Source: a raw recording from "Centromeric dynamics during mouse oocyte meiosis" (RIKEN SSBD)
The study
Confocal time-lapses of mouse oocytes in meiosis, made to study SUMO, PIAS ligases, Sgo2 and PP2A at centromeres, and centromeric cohesion.

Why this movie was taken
It is one of several recordings of oocytes expressing mNeonGreen-CENP-C. Other files show the fusion joined to PIAS1 or to dominant-negative PIAS1 (C350S), so this oocyte is probably a comparison without PIAS1; the record does not say so. Left panel: green is mNeonGreen-CENP-C, a centromere protein; magenta is H2B-mCherry, marking chromosomes. It is a maximum projection of 10 planes 2.7 µm apart, so depth is lost and spots at different heights can overlap. Right panel: transmitted light, middle plane only. Each panel is about 30 µm wide (0.068 µm per pixel). There are 59 frames, about 15 min apart, from 0 to 872.7 min; 6 are missing and black. The stage at the first frame is not recorded, and no treatment during filming is stated. Jumps of the whole field are probably microscope re-centring. Images are smoothed, gamma 0.8, with fixed contrast per channel; bleaching is uncorrected, so dimming alone need not mean protein loss.
Question the movie was meant to answer (inferred): how do the CENP-C signal and the chromosomes change in position, arrangement and brightness over the recording, and when?

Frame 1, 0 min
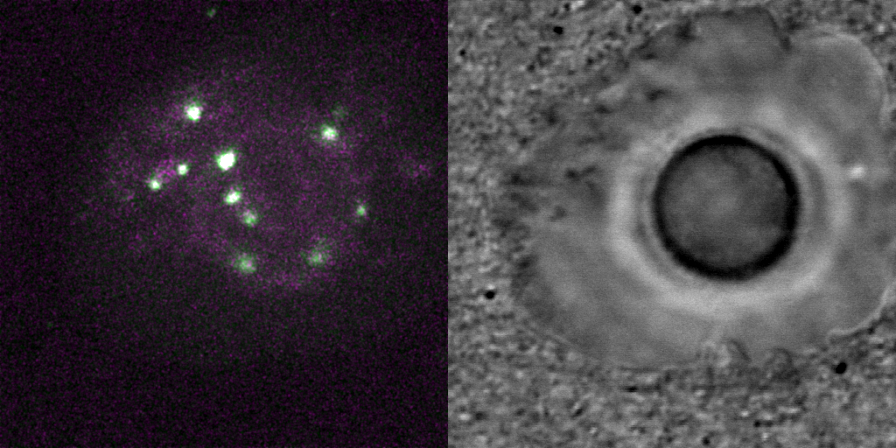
This is a fully grown or nearly grown mouse oocyte, still in meiotic prophase I arrest or just about to leave it. Its large nucleus, the germinal vesicle, holds 20 bivalents, each a pair of homologs joined by crossovers and cohesin. CENP-C sits on the inner kinetochore and marks each centromere, while H2B marks chromatin. When Cdk1 activates, the envelope normally breaks down, chromosomes condense, a spindle assembles and homologs separate into oocyte and polar body. Centromeric cohesin, protected by Sgo2-PP2A, holds sister chromatids together until meiosis II. The movie will follow centromeres and chromosomes, probably as a baseline for the PIAS1 recordings.

Here the nucleus still excludes the granular cytoplasm and encloses a compact nucleolus about 10 µm wide, so envelope breakdown is not evident. Its lobed, scalloped border may mean the envelope is wrinkling before breakdown, but one frame cannot show that. CENP-C forms only about ten foci of unequal brightness, far fewer than the 40 homologous centromeres, so many are probably clustered in shared chromocentres or overlap in projection. Several foci lie along the nucleolar edge, and others farther out. H2B is faint and diffuse, with a weak partial rim around the nucleolus, so the chromatin has not condensed into distinct bivalents.

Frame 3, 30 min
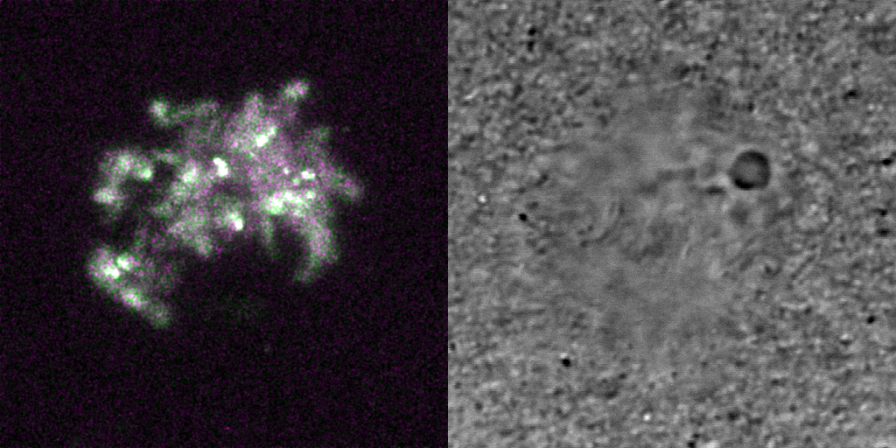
The oocyte has resumed meiosis: the nuclear envelope broke down between 15 and 30 min. At 15 min the nucleus still had a continuous outline along most of its edge and a full-sized nucleolus; now there is no boundary, only a smoother zone that organelles have not fully invaded. The nucleolus has shrunk to a sphere under 3 µm, probably a remnant, as Cdk1 activity is known to disassemble nucleoli. The lobes seen at 0 min had largely smoothed by 15 min, so they were not steady progress toward breakdown.

H2B now marks thick, condensed chromosome threads, though individual bivalents cannot be separated. CENP-C forms smaller foci, some closely paired, so the shared centromere clusters are probably coming apart as chromosomes individualise. mNeonGreen-CENP-C also lines the arms, perhaps because excess fusion binds general nucleosomes once chromatin compacts; bleed-through from H2B-mCherry is a less likely alternative. The chromosomes are scattered, with no sign yet of spindle alignment.

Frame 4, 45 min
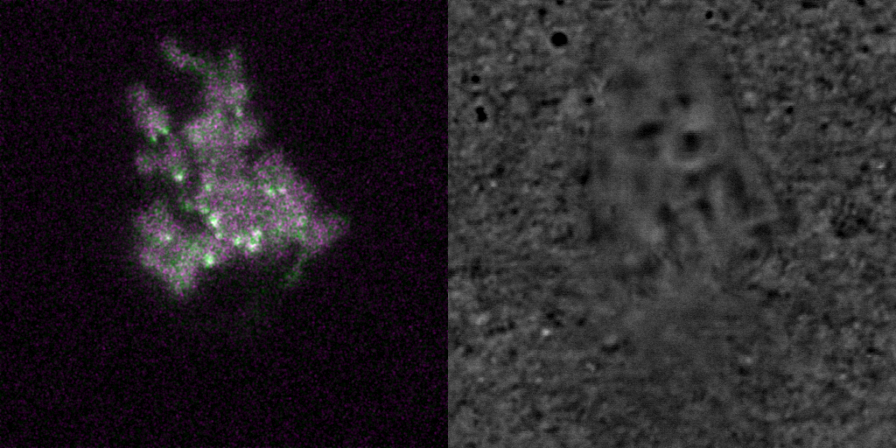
The chromosomes are drawing together after envelope breakdown, probably under the pull and push of microtubules assembling among them. The set has narrowed from about 19 to 15 µm across and its arms have merged into a nearly continuous mass, with a few chromosomes still protruding. Many CENP-C foci now sit along one border of that mass and beside an internal cleft. In other mouse oocytes, chromosomes gather around a central microtubule ball at this stage, so these centromeres may be facing it, but microtubules are unlabelled and overlap in projection could mimic this.

CENP-C foci are smaller and more separate, consistent with continued dispersal of the clusters. Both foci and arms are dimmer, which bleaching or a shift in depth could cause. CENP-C on the arms has fallen relative to H2B, which argues further against bleed-through. The cytoplasm still leaves a smooth, organelle-poor zone around the chromosomes, and a small ring there may be the nucleolar remnant. No metaphase plate has formed.

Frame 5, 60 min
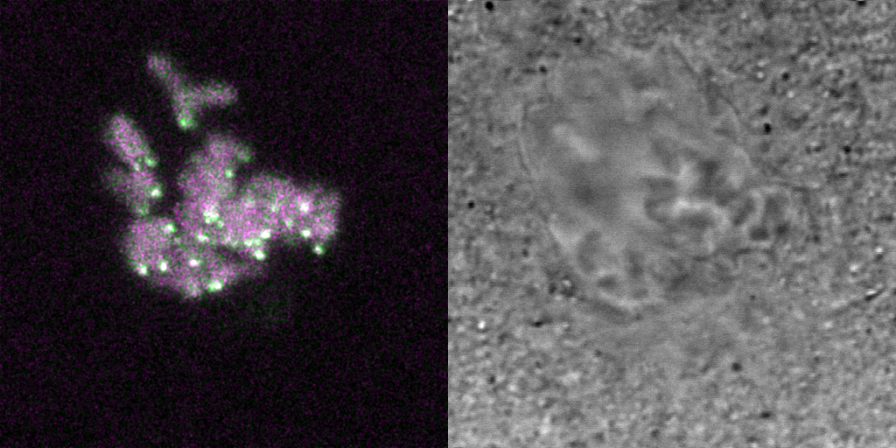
The bivalents are condensing and becoming individually recognisable as prometaphase proceeds. The arms have smoother, thicker outlines, and one detached Y-shaped body, probably a bivalent held by a crossover, carries a CENP-C focus at the tip of its short stem. Such terminal foci fit mouse telocentric chromosomes. CENP-C now forms more than 20 sharper, brighter foci, consistent with further centromere dispersal. H2B also brightened, so depth probably contributed to the 45 min dimming and bleaching cannot explain it alone; the brighter foci need not mean CENP-C loading.

The full set still spans about 16 µm, so gathering has stalled overall. The detached bivalents point their centromeres toward the main group, as if kinetochores lead them inward, but other foci line the group's outer edge, so evidence for one central microtubule ball is mixed.

A thin outline again borders part of the organelle-poor zone, perhaps membrane remnants; chromosomes appear to extend beyond it, arguing against an intact nucleus. No metaphase plate has formed.

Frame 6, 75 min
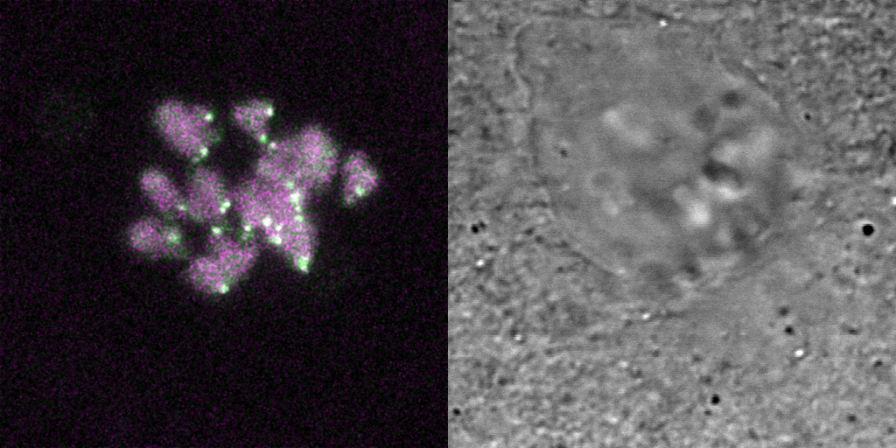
The bivalents are compacting and separating as prometaphase continues, 45 to 60 min after envelope breakdown. The merged mass has opened into several stubby, rounded bodies around one larger cluster. The long-armed Y-shaped bivalent is no longer recognisable; it may have shortened or turned end-on, and 15 min between frames is too long to track it. Condensin-driven shortening of the arms is the likely cause.

The set still spans about 17 by 13 µm, so its chromosomes have rearranged without gathering tightly. CENP-C foci on most detached bodies along one flank face the cluster, which modestly strengthens the idea that kinetochores are engaging microtubules inside the set. Foci at the outer tips of other bodies still argue against a simple central ball. Two upper bodies each carry two well-separated foci, possibly the centromeres of paired homologs, but both can lie on one face, so this is not evidence of bi-orientation.

Organelles remain excluded around the chromosomes, and no metaphase plate has formed.

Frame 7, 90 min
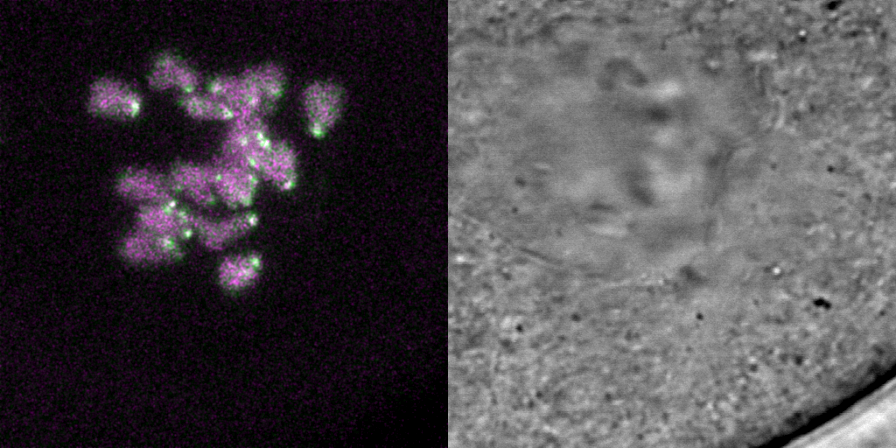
The oocyte is loosening its chromosomes rather than gathering them, 60 to 75 min after envelope breakdown. The single large cluster seen at 75 min has opened into an irregular chain of stubby bodies around chromosome-poor gaps, and the set now spans about 17 by 16 µm, up from 17 by 13. Roughly 15 bodies can be told apart, approaching the 20 bivalents expected, so individualisation and compaction are continuing. In other mouse oocytes, growing microtubules push chromosomes outward onto the surface of the early spindle; that could be starting here, but a changed viewing angle could also widen the projection.

CENP-C foci on the three most detached bodies lie on sides facing roughly inward, again suggesting kinetochore engagement, though one cluster body still points its focus outward. A curved lower body has foci near both ends, about 4 µm apart; it may be a stretched bivalent or two overlapping chromosomes.

The organelle-poor zone has lost much of its sharp outline, consistent with envelope remnants dispersing or a focus change. No plate has formed.

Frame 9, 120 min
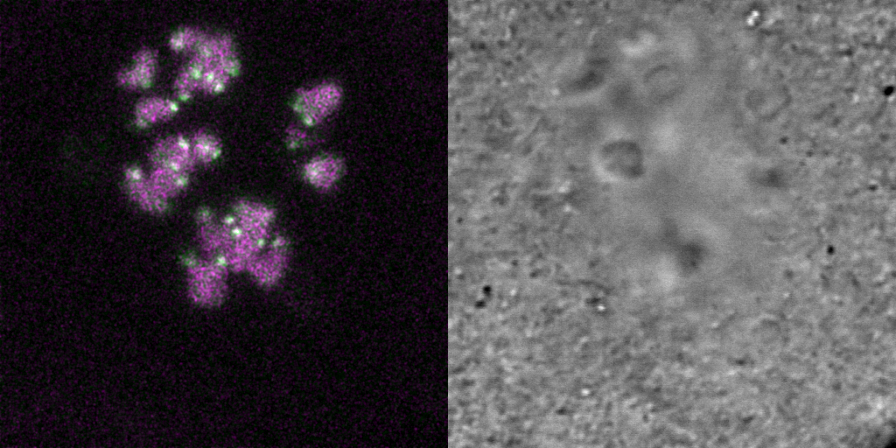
The chromosomes are now arranged around a shared centre, 90 to 105 min after envelope breakdown. The chain of bodies at 90 min has become an open ring, about 15 by 19 µm, around a chromosome-free space roughly 5 by 7 µm. This strengthens the idea that microtubules are pushing bivalents outward onto the surface of an early spindle. Chromosomes spread over a whole sphere should also project across its middle; the empty centre therefore favours a belt seen nearly end-on, like the prometaphase belt known from other mouse oocytes. Microtubules remain unlabelled, so the spindle is inferred.

CENP-C foci mark the inward side of the upper cluster and of several detached bodies on both flanks, as expected if kinetochores face the spindle and arms point out. The lower and left clusters are mixed, with some foci outermost, so orientation is incomplete. The outward foci noted earlier look less like evidence against a central microtubule mass. Bi-orientation cannot be judged yet.

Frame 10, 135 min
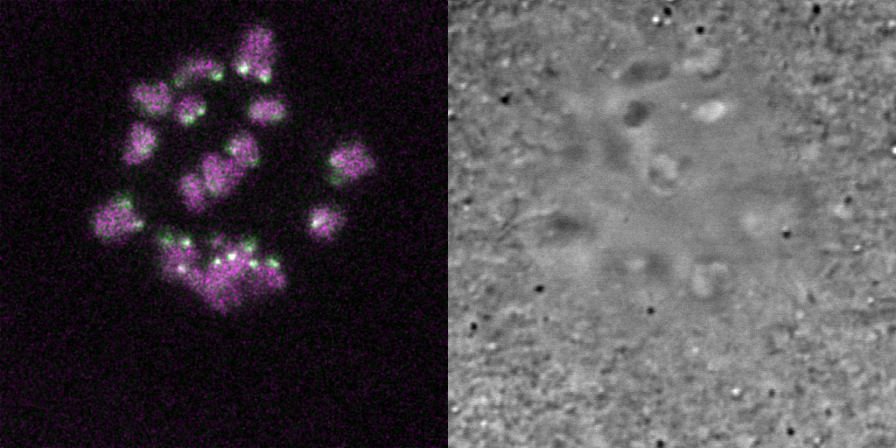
The bivalents are spreading farther apart, with their centromeres turned more consistently inward, 105 to 120 min after envelope breakdown. The set has widened from about 15 to 19 µm while its height stayed near 19 µm, and the upper and left clusters have broken into well-separated single bodies. Growing microtubules probably push the arms outward while kinetochores stay engaged with the spindle.

CENP-C supports this: foci line the inward border of the lower cluster, which was mixed at 120 min, and sit on the inward sides of the flanking bodies. The uppermost body carries two foci about 1.5 µm apart on its inner end, probably homologous centromeres both facing the spindle, so stretching toward opposite poles is not evident there. A curved neighbour has foci at both ends and is a better candidate.

Three bodies now cross the formerly empty centre, which weakens my end-on belt reading; a shell of chromosomes around a rounded spindle, or a tilted belt, fits better. No plate has formed.

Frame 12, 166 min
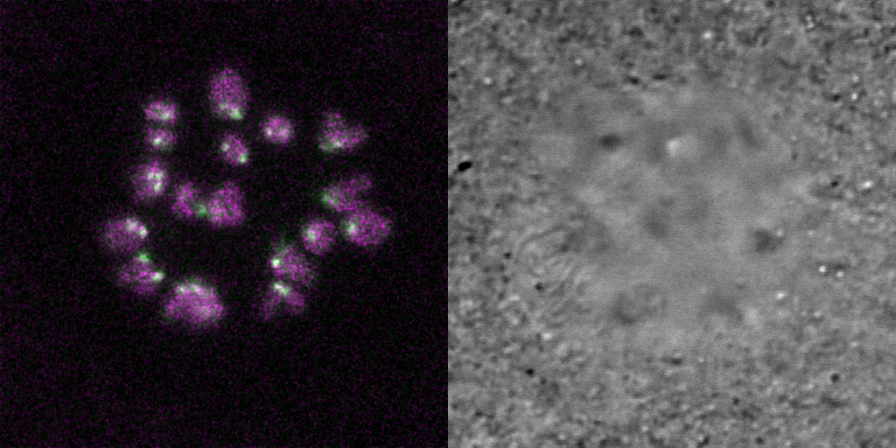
The oocyte has resolved its last large chromosome cluster, 135 to 150 min after envelope breakdown. The lower mass first split into two groups and has now given way to one broad, probably multi-chromosome body and two smaller bodies farther along the flank. About 17 bodies can be told apart, close to the 20 bivalents expected. The set remains about 19 by 17 µm, so outward expansion has largely stalled while chromosomes redistribute around the shell.

CENP-C foci sit on the inward side of nearly all bodies in the lower half and along the right flank, with arms outward. This supports kinetochores attached to a central, unlabelled spindle. One lower-left body carries two foci about 1.6 µm apart, both facing inward; these are probably homologous centromeres not yet pulled apart.

Two bodies still cross the interior with a diffuse CENP-C focus between them, so a shell or tilted belt remains the better reading. Organelles are still excluded from the enclosed region, as around other oocyte spindles. There is no plate, and bi-orientation is not evident.

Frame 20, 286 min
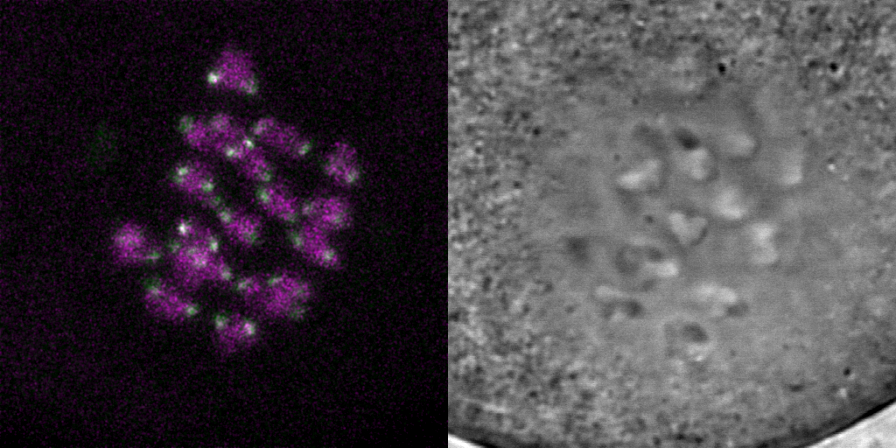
The oocyte has moved its bivalents from a ring into a stretched, largely bi-oriented arrangement, about 4.4 h after envelope breakdown. At 181 and 196 min nearly all bodies formed one clear ring about 18-20 µm wide, with CENP-C mostly inward and most bodies sharp together in the transmitted-light plane. This favours a flattened prometaphase belt seen nearly end-on over a shell. By 226 min chromosomes filled the interior and many carried CENP-C at opposite ends, so the transition fell between 196 and 226 min, across one missing frame; later frames mainly show better alignment.

Many bivalents now lie roughly parallel, with paired foci about 2–3.5 µm apart, up from roughly 1.5 µm. Kinetochores of homologs are probably being pulled toward opposite poles of an unlabelled spindle, while chiasmata and arm cohesion resist. At 256 min two faint CENP-C-channel patches, about 20 µm apart, flanked the set along the bivalents' axis, as spindle poles might. A belt first seen end-on must also have turned into the imaging plane, which alone would expose such separation, so bi-orientation may have begun before it became visible.

The bivalents remain staggered across about 17 by 21 µm, with no tight plate and no homolog separation evident.

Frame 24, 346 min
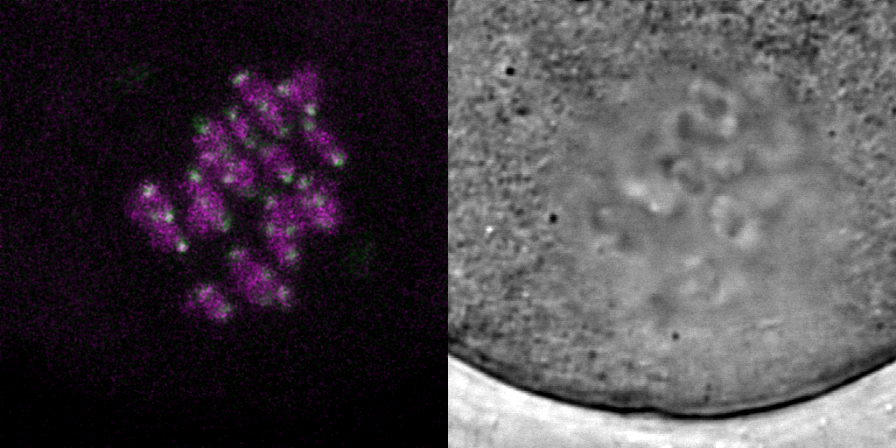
The oocyte is still in prometaphase about 5.4 h after envelope breakdown, keeping its bivalents under bipolar tension while they shuffle along the spindle. Most bivalents still carry CENP-C foci at opposite ends, about 2-4 µm apart and similar to 286 min, so homologs are being pulled but remain joined. CENP-C on the arms has fallen to about a fifth of the H2B signal, from near parity at 30 min, while the foci stay distinct, so the fusion has probably left most general chromatin.

Two faint, diffuse patches persist in the CENP-C channel and flank the chromosomes about 18-20 µm apart at 331 and 346 min. Similar patches flanked the set at 75, 120 and 256 min, but none did when the belt was seen end-on. At 346 min their line roughly matches the bivalents' long axis, so they probably mark spindle poles. CENP-C is not expected there, so nonspecific fusion accumulation or autofluorescence is possible. This strengthens the case for real bi-orientation.

Congression has been uneven: bivalents formed staggered rows at 316 and 331 min, then the set shrank from about 18 by 20 to 15 by 17 µm by 346 min. This may be tightening, but tilt could mimic it. The set's centre also lies perhaps 2-3 µm nearer the cortex, too little to establish spindle migration. There is no tight plate or anaphase.

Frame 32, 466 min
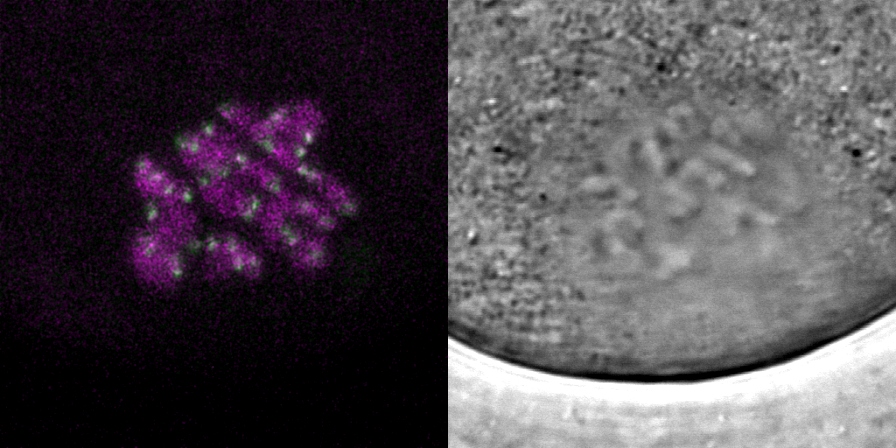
The oocyte is nearing metaphase I about 7.4 h after envelope breakdown, gathering its bivalents into a shorter, denser set while homologs stay joined. Progress was uneven: the set opened to about 17 by 18 µm at 391 min, so the contraction at 346 min was transient. One bivalent lagged apart from the rest until at least 421 min, but by 451 min the stragglers had drawn in, and the set now spans about 15 by 13 µm.

Neighbouring bivalents lie in parallel, many with CENP-C foci at opposite ends about 2-4 µm apart. Kinetochores are probably adjusting position along the inferred spindle under steady tension, resisted by arm cohesion. The faint polar patches moved from about 20 µm apart at 346 min to 25 µm at 406 and 28 µm at 436 min, so the spindle was probably lengthening, although turning into the imaging plane could add to this. From 451 min only one patch shows, so the shorter set may partly reflect the spindle tilting.

Bivalents remain staggered over about 12-14 µm along their axis, so this is not a tight plate. The set's centre stayed about 16-19 µm from the nearest visible cortex until 436 min, then came within about 13 µm by 466 min. The spindle may be migrating outward, but a turning oocyte could mimic this. No anaphase is evident.

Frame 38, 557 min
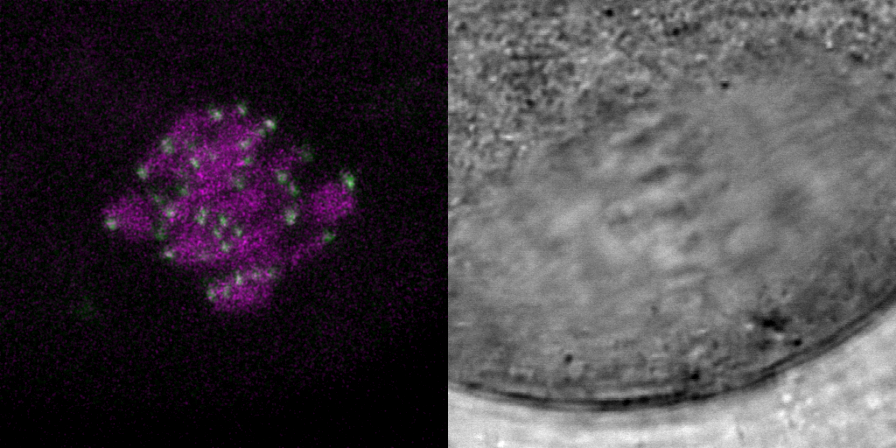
The oocyte still holds its homologs together under bipolar tension about 8.9 h after envelope breakdown, while its spindle appears to turn relative to the viewer. At 481 and 497 min about 19 compact bodies stood apart, with CENP-C near their centres or in close pairs, and no polar patches flanked them. This fits about 20 bivalents viewed nearly along the spindle axis; temporary loss of tension is less likely because the whole set changed together. From 512 min the bivalents overlapped again and CENP-C foci spread to opposite ends, as in a side view, and by 542 min faint patches again flanked the set, about 21 µm apart. Now transmitted light shows parallel bivalents midway along an elongated, organelle-poor zone, probably the spindle.

Two bodies, their CENP-C foci pointing outward, lie apart on opposite sides of the group, roughly along that axis, so alignment is probably incomplete. No anaphase is evident, and the set made no further net approach to the cortex, staying about 13-14 µm from it.

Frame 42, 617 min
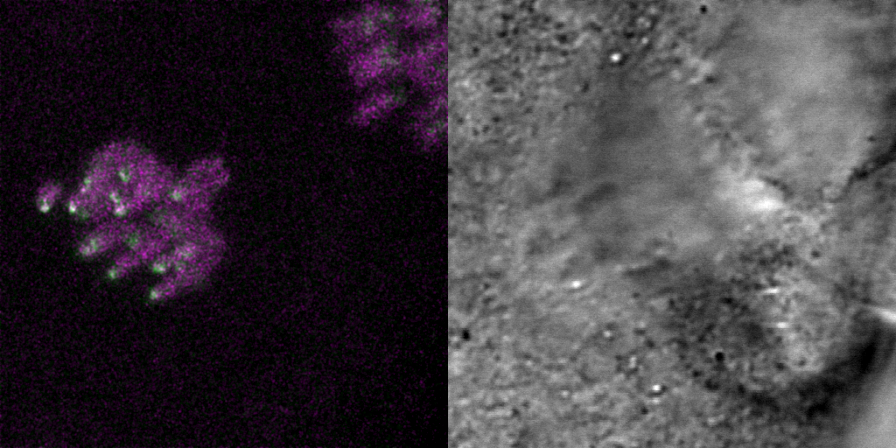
The oocyte has entered anaphase I, separating its homologs between 602 and 617 min, about 9.5-10 h after envelope breakdown. By 587-602 min it had formed its clearest metaphase I plate, about 15 by 11 µm, with CENP-C foci along both long borders, polar patches about 30 µm apart and one body still protruding. Now two chromosome groups lie at least 20 µm apart. In the fully visible group, CENP-C tips lead and arms trail, as expected when kinetochores are pulled poleward. The second group is blurred and cut off, so equal partition cannot be checked.

CENP-C also returned to the chromosome arms: relative to H2B its arm signal rose about threefold, from 0.12 to 0.37, in the visible group and to about 0.3 in the other. Bleaching, better focus or bleed-through would not raise this ratio, so the fusion has probably re-bound general chromatin. Cdk1 inactivation drives anaphase in mouse oocytes (PMC6168559) and may permit this, but is not reported here.

Separase has probably removed arm cohesin, while Sgo2-PP2A is known to protect centromeric cohesin; sister cohesion is not resolved. One small body runs ahead of its group, perhaps a dyad or single chromatid. The surface is newly indented beside the inferred midzone, and the second group sits in a smooth, partly bordered region, so polar body extrusion has probably begun, without evident completed cytokinesis.

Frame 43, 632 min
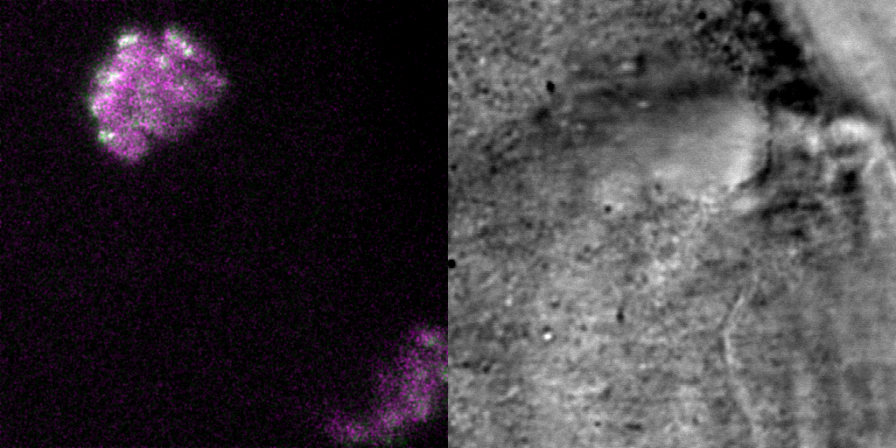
The oocyte is completing homolog separation, reaching late anaphase or early telophase I about 10-10.3 h after envelope breakdown. The two chromosome groups now lie at least 26-27 µm apart, up from about 20 µm, probably because the spindle between them is elongating, though tilt affects projected distances.

The better-seen group has packed from loosely spread dyads about 13 µm across into a mass about 9 µm wide. CENP-C foci still line its border away from the other group, so kinetochores lead and arms follow. The small leading body is no longer separate; it probably rejoined the mass, although overlap could hide it. H2B is about twice as bright, which packing or focus can explain. CENP-C on the arms rose further, from 0.37 to about 0.5 of the H2B signal, and to 0.4 in the second group. Packing alone should brighten both markers alike, so the fusion is probably still accumulating on general chromatin in both sets.

The separation axis has turned by roughly 80°, along with the nearby cell surface, suggesting that the whole oocyte rolled. The second group, still cut off, lies beyond a thin membrane-like line. That line and the adjacent surface indentation suggest advancing polar body cytokinesis, but do not show abscission.

